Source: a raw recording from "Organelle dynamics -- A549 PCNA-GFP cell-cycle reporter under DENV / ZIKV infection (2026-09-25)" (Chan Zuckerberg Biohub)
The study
Live A549 human lung adenocarcinoma cells, endogenously tagged with PCNA-GFP, were left uninfected or infected with Dengue or Zika virus at MOI 5 (70,000 cells seeded per well) and imaged in 3D on the mantis correlative label-free and light-sheet microscope. With this marker, 33 fields were filmed per condition.

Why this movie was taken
It is one field of the uninfected control, for comparison with the infected wells; nobody chose it for what it shows. Left: PCNA fluorescence (white), a reporter of DNA replication foci and S phase. Right: label-free phase of the same field, one plane. There are 91 frames, 30 min apart, from 3 h to 48 h after the other wells were infected; this well received no virus. Scale 0.227 µm per pixel. The fluorescence is a projection that may not span the cells' whole depth, shown at fixed contrast with gamma 0.55, so the brightest parts can saturate. Bleaching, drift and focus are not corrected. Fields of one well can overlap, so they are not independent replicates.

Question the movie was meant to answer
Without virus, how do the PCNA signal and the cells' appearance, number and position behave over 45 h, if they change at all?

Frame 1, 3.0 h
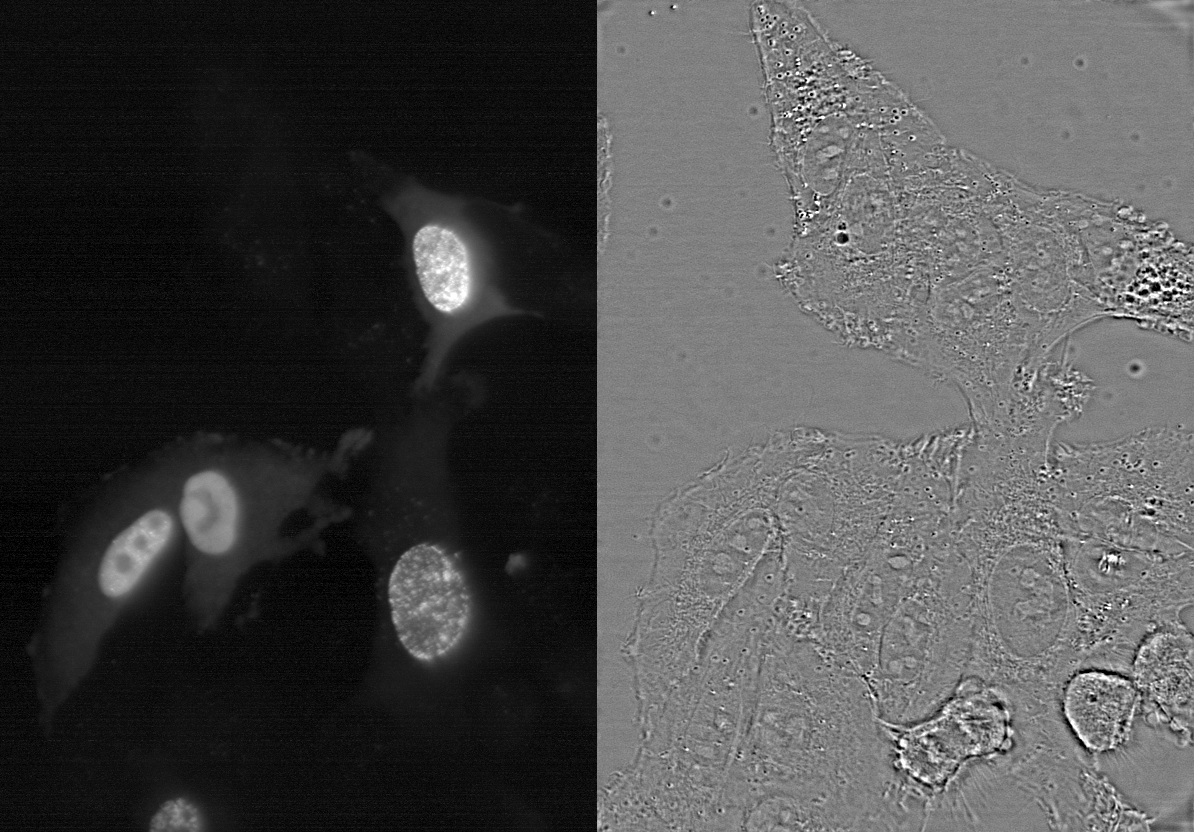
A549 cells are lung carcinoma epithelial cells that spread, crawl and divide, and here they proliferate without virus as the baseline for the Dengue and Zika wells. PCNA is the ring-shaped clamp that holds DNA polymerases on their template. It is diffuse in the nucleus in G1 and G2, gathers into foci where DNA is copied in S phase, and is known to spread through the cell once the nuclear envelope breaks down in mitosis. The tagged protein therefore lets each cell's cycle be followed.

The population is unsynchronised. The brightest nucleus, the large nucleus in the lower sheet and one at the field's edge are packed with foci, so these cells are replicating; how far each has got through S cannot be told from one frame. Of the neighbouring pair, one nucleus has smooth PCNA excluded from its nucleolus, fitting G1 or G2, while the other is slightly mottled and could be near an S-phase boundary. Phase shows many more nuclei than PCNA does, so only some cells carry clear tag, and the reporter samples a minority. Most cells lie flat in sheets joined by a narrow bridge, with about a quarter of the field still open substrate to move into. A few are rounded, one with a blebbed edge; they could be mitotic, poorly attached or dying, and a single frame cannot decide.

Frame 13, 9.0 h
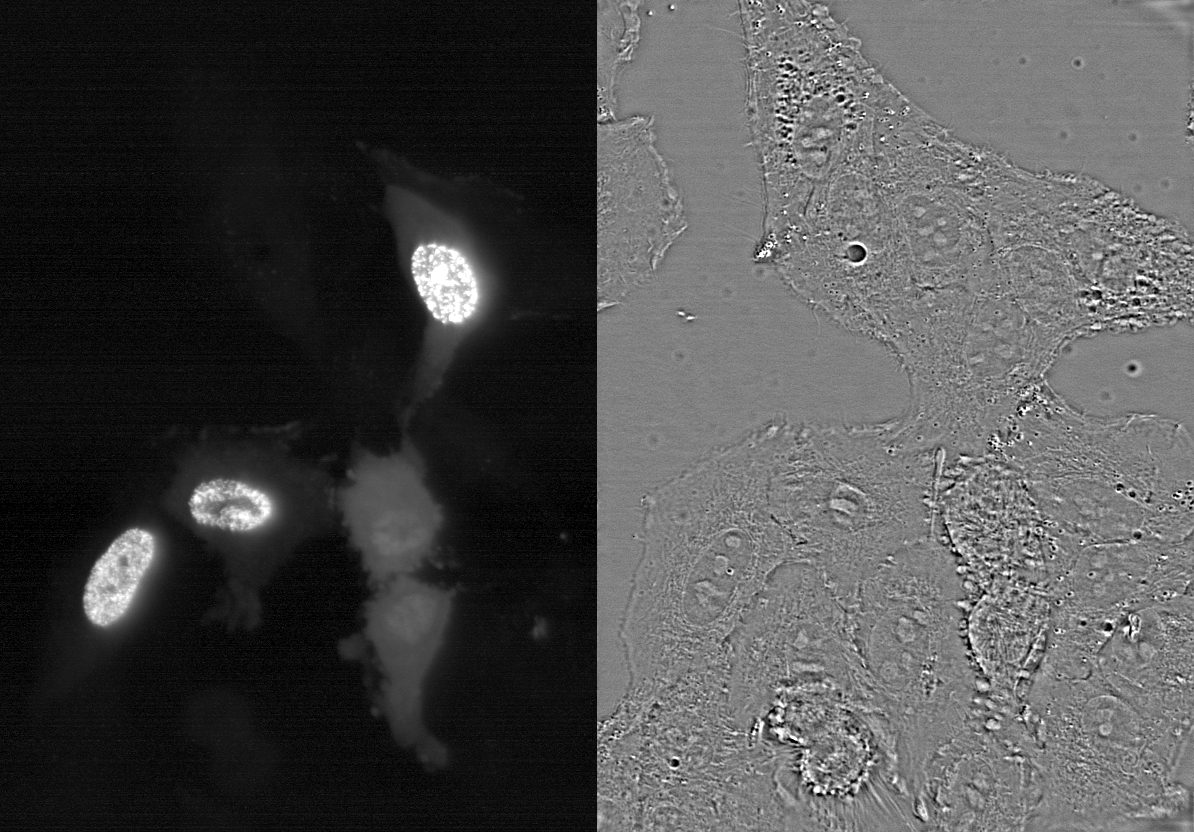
The labelled cells carry on cycling without virus, and one completes S phase, G2 and mitosis. In the large nucleus, the foci coarsen through 4 to 4.5 h and dwindle to a few spots beside the nucleolus at 5 h, as late S ends and replication finishes. PCNA is then smooth from 5.5 h, giving a G2 of roughly 3 h. The cell draws in at 8 h and at 8.5 h is a sphere with PCNA spread evenly through it, so the envelope has opened. At 9 h two adjoining daughters hold PCNA through the whole cell, only faintly enriched in their nuclei, and nuclear import has probably just resumed.

The mottled neighbour enters S at 3.5 h. Its partner, smooth until 7 h, shows foci at 7.5 h, so it was in G1. The brightest nucleus replicates throughout.

The rounded cells at the lower sheet flatten by 5 h, arguing against death. Another rounds at 8 h and is flat by 8.5 h, while a barely tagged cell is two adjoining blebbed bodies at 9 h, each holding faint PCNA, so it has divided. A cell beyond the channel advances onto open substrate.

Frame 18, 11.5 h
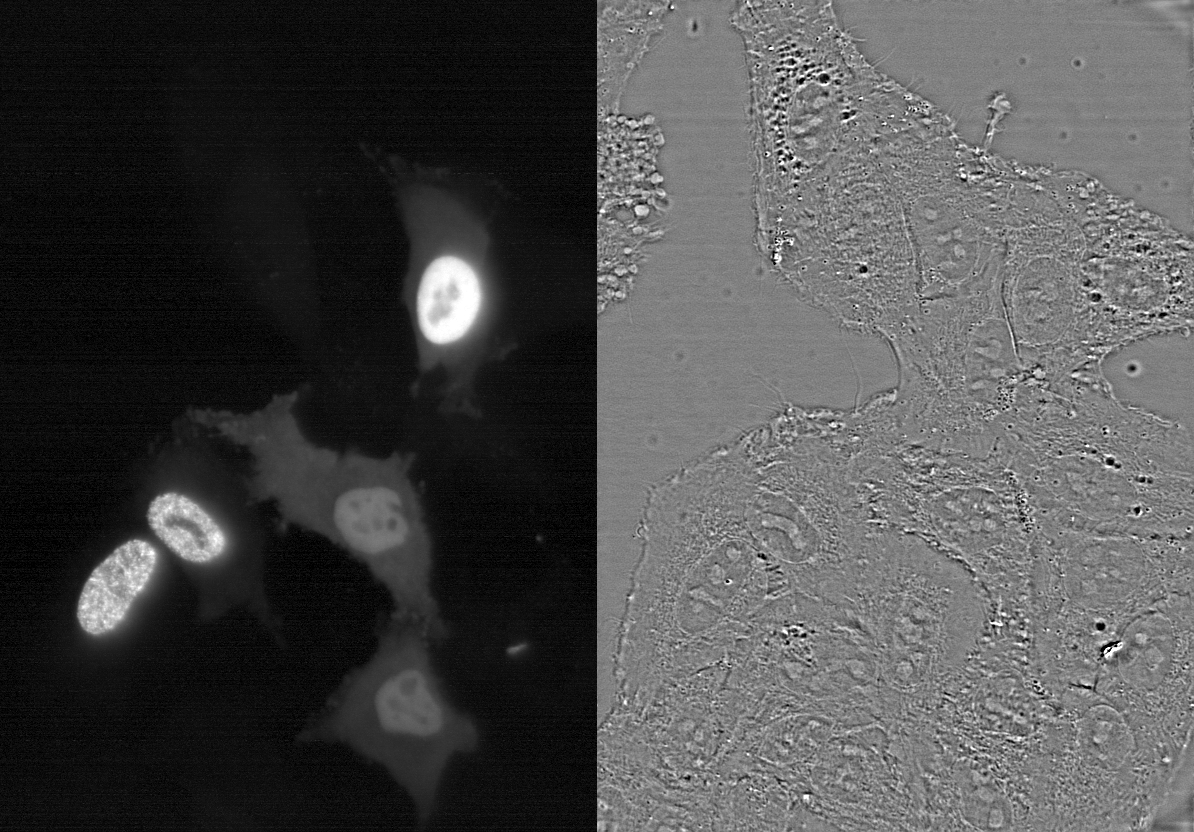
The brightest cell finishes replicating and enters G2. Its PCNA foci grow coarser and more separate by 10 to 10.5 h, thin out over a rising diffuse pool at 11 h, and are gone at 11.5 h, leaving smooth PCNA excluded from nucleoli. The clamps are probably being unloaded as the last, late-replicating domains finish. With foci already present at 3 h, its S phase lasted at least 8 h.

The two daughters rebuild interphase nuclei: PCNA concentrates there from 9.5 h and nucleoli stand out by 10 h, supporting resumed import. They show no foci, as expected in early G1, and much PCNA stays cytoplasmic. They spread and draw apart, one pushing a broad protrusion toward the replicating pair, which remains in S.

The barely tagged pair that split at 9 h flattens by 9.5 to 10 h, the usual respreading after division. A cell at the field's edge retracts, leaving fibres at 11 h, and is blebbed at 11.5 h; mitosis is plausible, but without PCNA signal it is unproven.

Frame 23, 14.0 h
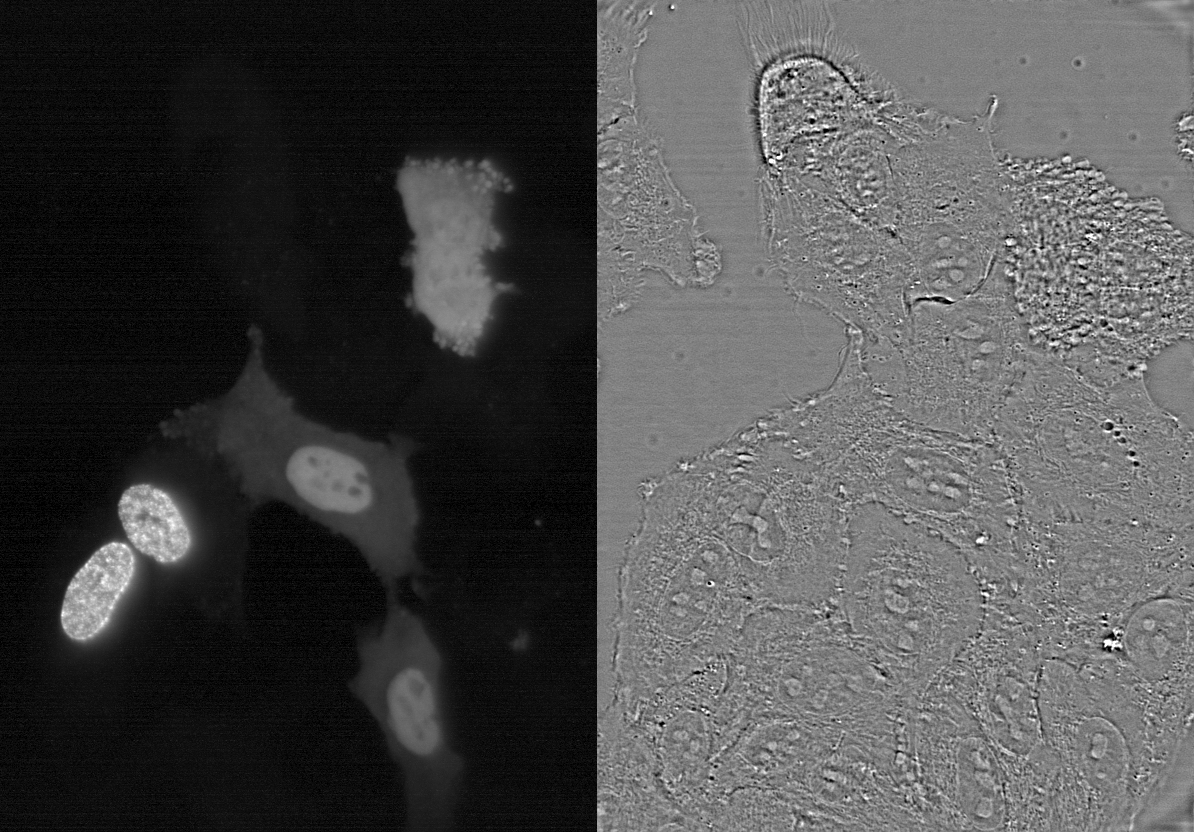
The brightest cell ends G2 and divides. PCNA stays nuclear and smooth until 12 h, then fills the drawn-in cell at 12.5 h as the envelope opens. At 13 h the cell is round, with a dark central bar where the metaphase chromosomes exclude PCNA, and by 13.5 h a cleft separates two blebbing daughters. Freed PCNA dilutes through the cell, so dimming need not mean destruction. G2 lasted only about 0.5 to 1.5 h, shorter than the first cell's 3 h; saturation could have hidden the last foci, making it shorter still.

Other cells divide too. A barely labelled cell rounds at 12 h and is two spreading daughters at 12.5 h. The granular neighbour rounds alongside the bright cell at 13 h and probably divides. Another granular cell is retracting at 14 h. The blebbed edge cell flattens, arguing against death.

The first daughters accumulate smooth nuclear PCNA, as expected in G1. The replicating pair stays in S, one nucleus for about 10 h.

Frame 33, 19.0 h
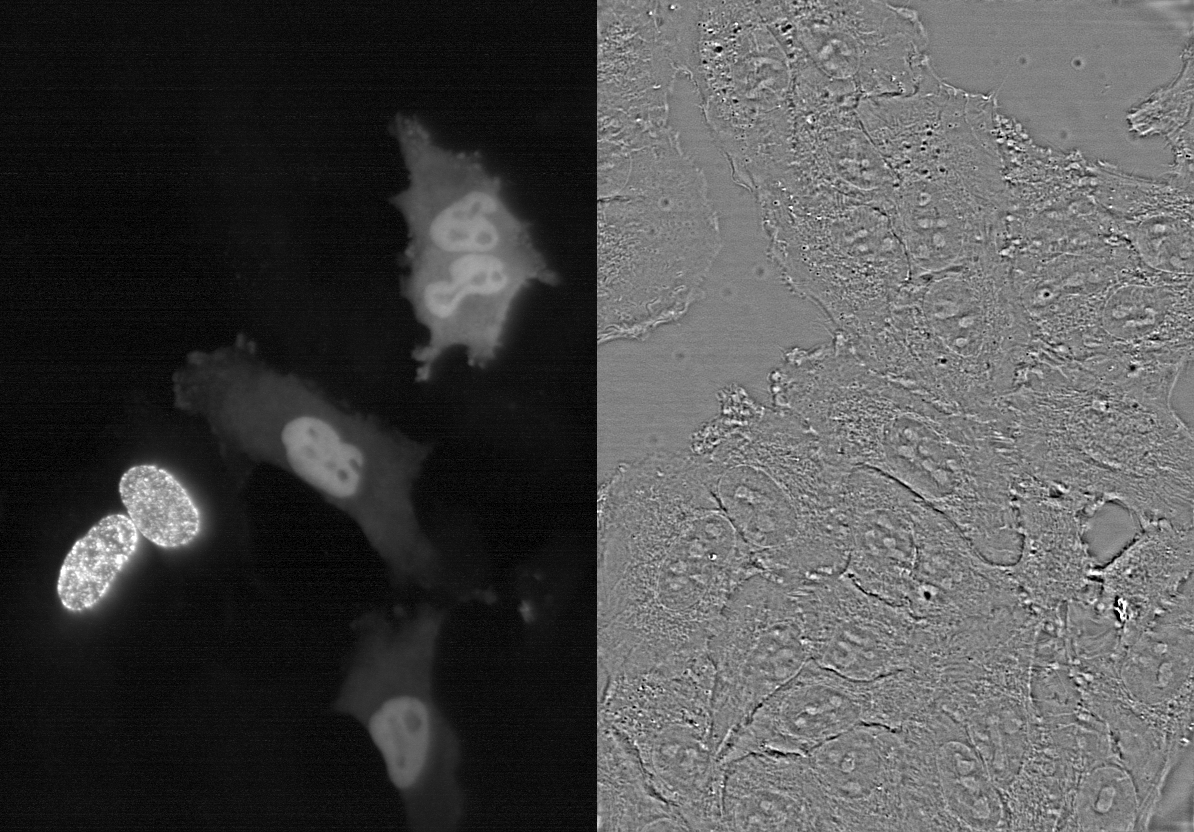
The bright cell's two daughters rebuild interphase nuclei slowly. PCNA still fills the blebbed cytoplasm at 14 h, and although nuclear outlines with nucleolar gaps show by 14.5 h, nuclear PCNA is only about twice the cytoplasmic level by 17 h and 2.5 times by 19 h, when it is smooth and excluded from nucleoli, as expected in G1. The first daughters reached a similar contrast within about 2.5 h, so import seems slower here, although thick, rounded cells could hide it. One nucleus is lobed. No clear boundary can be traced between the two, but a cleft had parted them at 13.5 h, so closely apposed daughters are likelier than a binucleate cell.

The replicating pair stays in S, one nucleus now for about 15 h; the lower nucleus's foci coarsen, suggesting it is nearer late S. The first daughters keep smooth PCNA ten hours after mitosis, so G1 is long.

Other cells keep dividing: a granular cell is two blebbed halves at 14.5 h, and one in the lower sheet retracts at 17 h, forms two rounded halves at 17.5 h and flattens by 19 h. Others round at 16 and 18.5 h and respread, their daughters unresolved. The sheet at the field's side advances, narrowing the open substrate.

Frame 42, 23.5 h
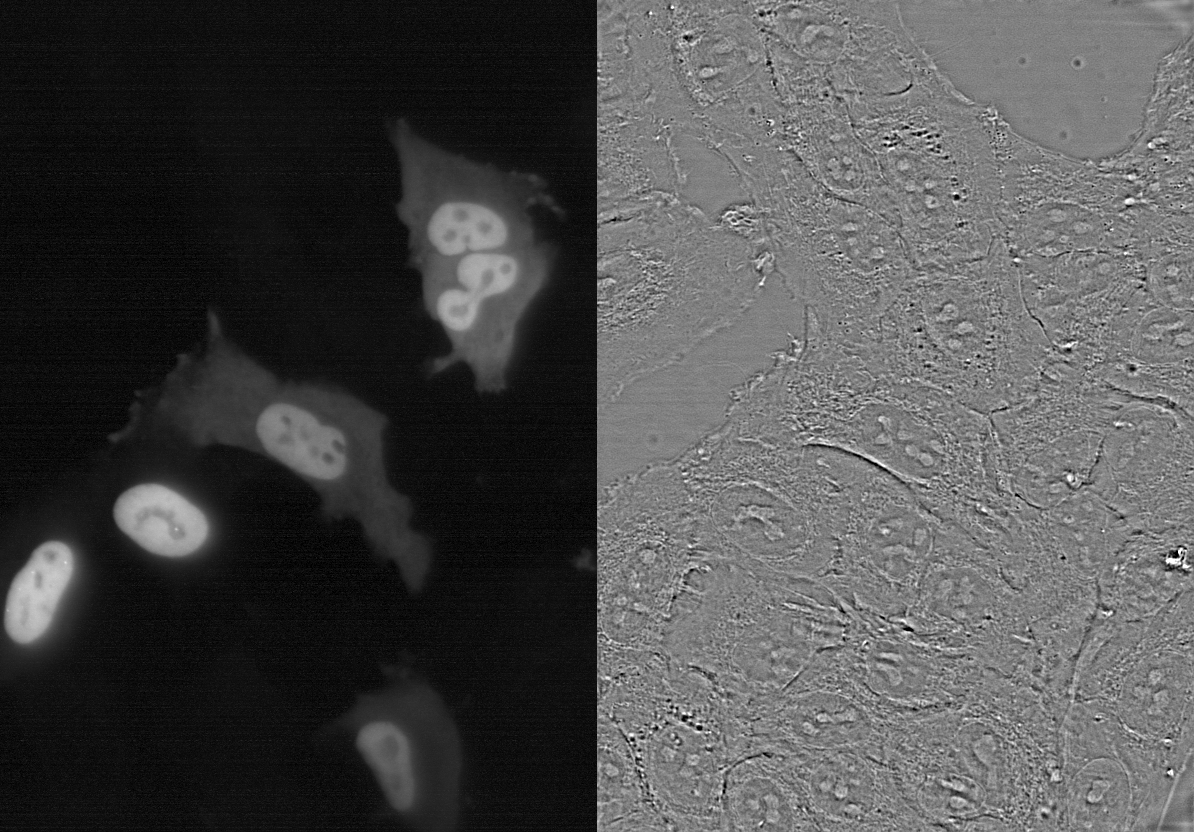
The replicating pair finishes S phase, one nucleus about an hour after the other. In the lower nucleus, PCNA foci coarsen through 21.5 h and are reduced to a few spots over a brighter diffuse pool at 22 h; its partner, still packed with coarse foci at 22.5 h, is almost clear at 23 h. Clamps are probably unloaded en masse as late domains finish, leaving a few spots, some by the nucleolus, on the last-replicating DNA. The first to start was the first to finish, and their S phases lasted about 18.5 and 15.5 h, long even without virus. Both have reached G2 or its threshold.

The first daughters remain smooth about 14 h after mitosis, extending their G1. The bright cell's two nuclei, one now dumbbell-shaped, lie close together, but from 22 h a dark line in phase runs between them, as expected of a border between two daughter cells rather than a binucleate cell.

Two unlabelled cells round, at 19.5 and 22 h, and each is flat again within an hour, plausibly dividing. Spreading cells close the hole that retraction opened in the lower sheet by 20 h, and the side cell now reaches across the channel.

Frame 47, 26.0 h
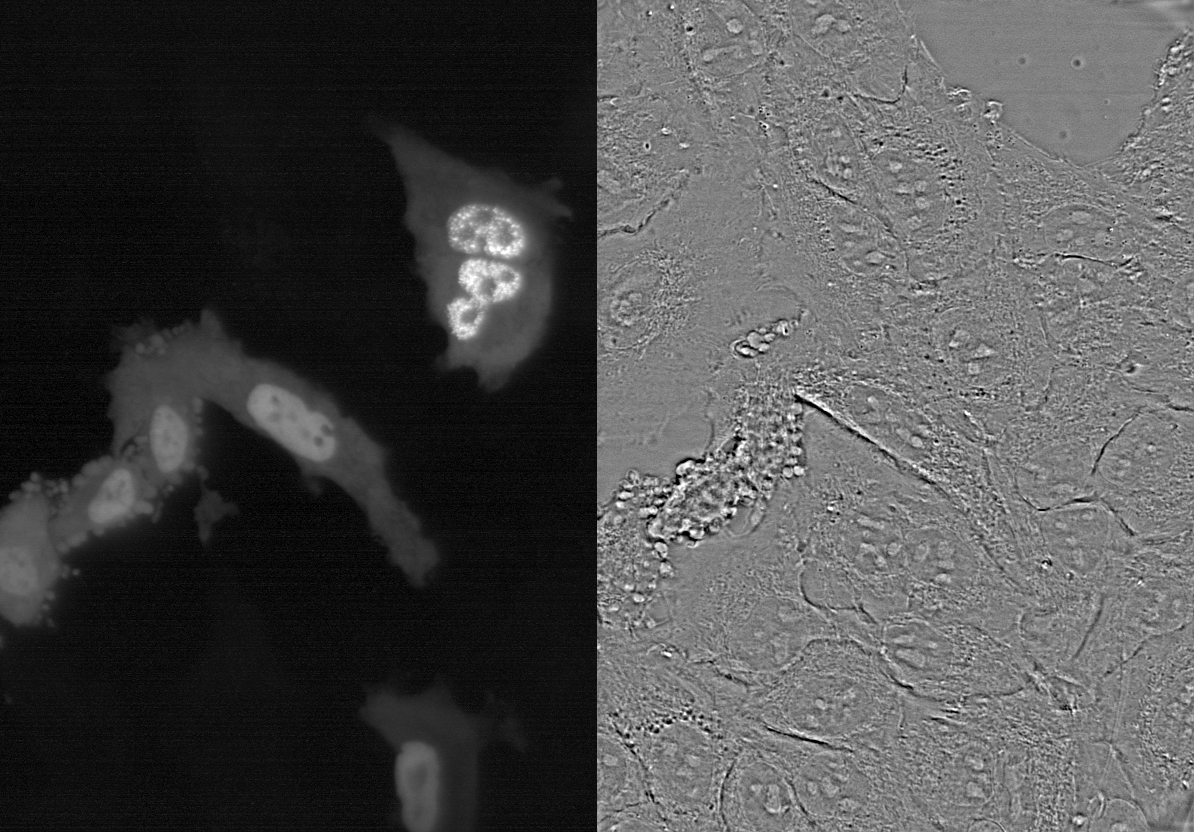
The replicating pair now leaves G2 and divides almost together. By 25 h the nucleolar gaps blur in the nucleus still fully in view, probably as nucleoli disassemble and chromosomes condense. At 25.5 h PCNA fills both contracted cells, so both envelopes have opened: the edge cell is round, while the other is elongated and blebbed with a PCNA-poor band toward each end, probably separating chromosomes in anaphase. By 26 h two daughter nuclei of that cell already concentrate PCNA amid vigorous blebbing, and the edge cell shows renewed nuclear enrichment. G2 lasted about 2 to 3 h, short beside their long S phase.

The bright cell's daughters enter S unevenly. The lobed nucleus fills with foci at 24.5 h and its neighbour only at 26 h, giving G1s of roughly 11 and 12.5 h. Nuclei sharing cytoplasm usually start S together, so this delay, like the phase line that still runs between them, fits two separate sisters.

The first daughters remain smooth 17 h after mitosis, so G1 varies widely without virus.

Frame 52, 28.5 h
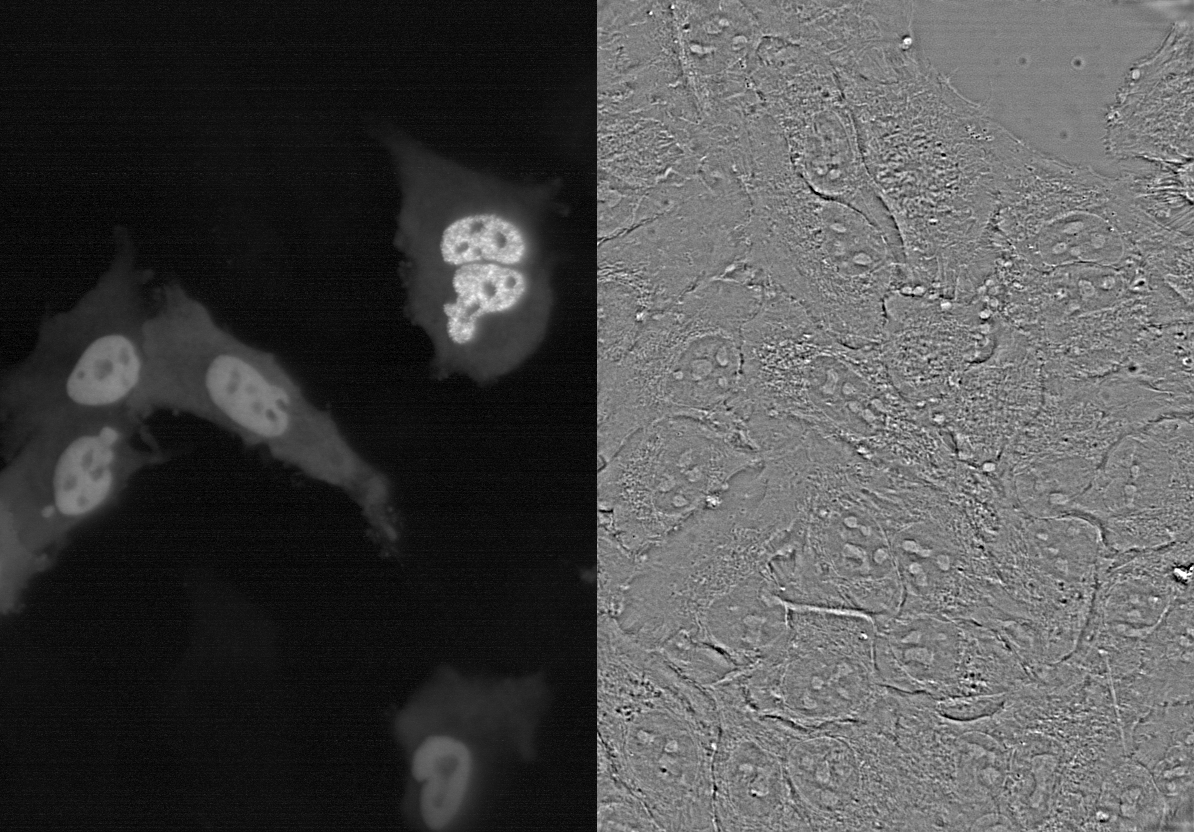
The two newest daughters rebuild interphase nuclei and spread into G1. Their nuclei swell to nearly twice their area in the plane, as expected when chromosomes decondense and import resumes, and clear nucleoli return by 26.5 to 27 h. Blebbing subsides by about 27.5 h as lamellae advance over the channel, so the contractile, poorly attached phase lasts about an hour. The lower daughter's nucleus carries a bud, and by 27.5 h a small PCNA-positive body sits beside its far pole. That body is probably a micronucleus around a missegregated chromosome, which can arise in carcinoma cells without virus.

The bright cell's two nuclei stay in S. Their foci become finer and more crowded, fitting early to mid S. The first daughters are still smooth 19.5 h after mitosis, so they are either in a very long G1 or have paused.

Two unlabelled cells round for about one frame each, at 27 and 28 h, then flatten. Both probably divide, although their daughters are not resolved.

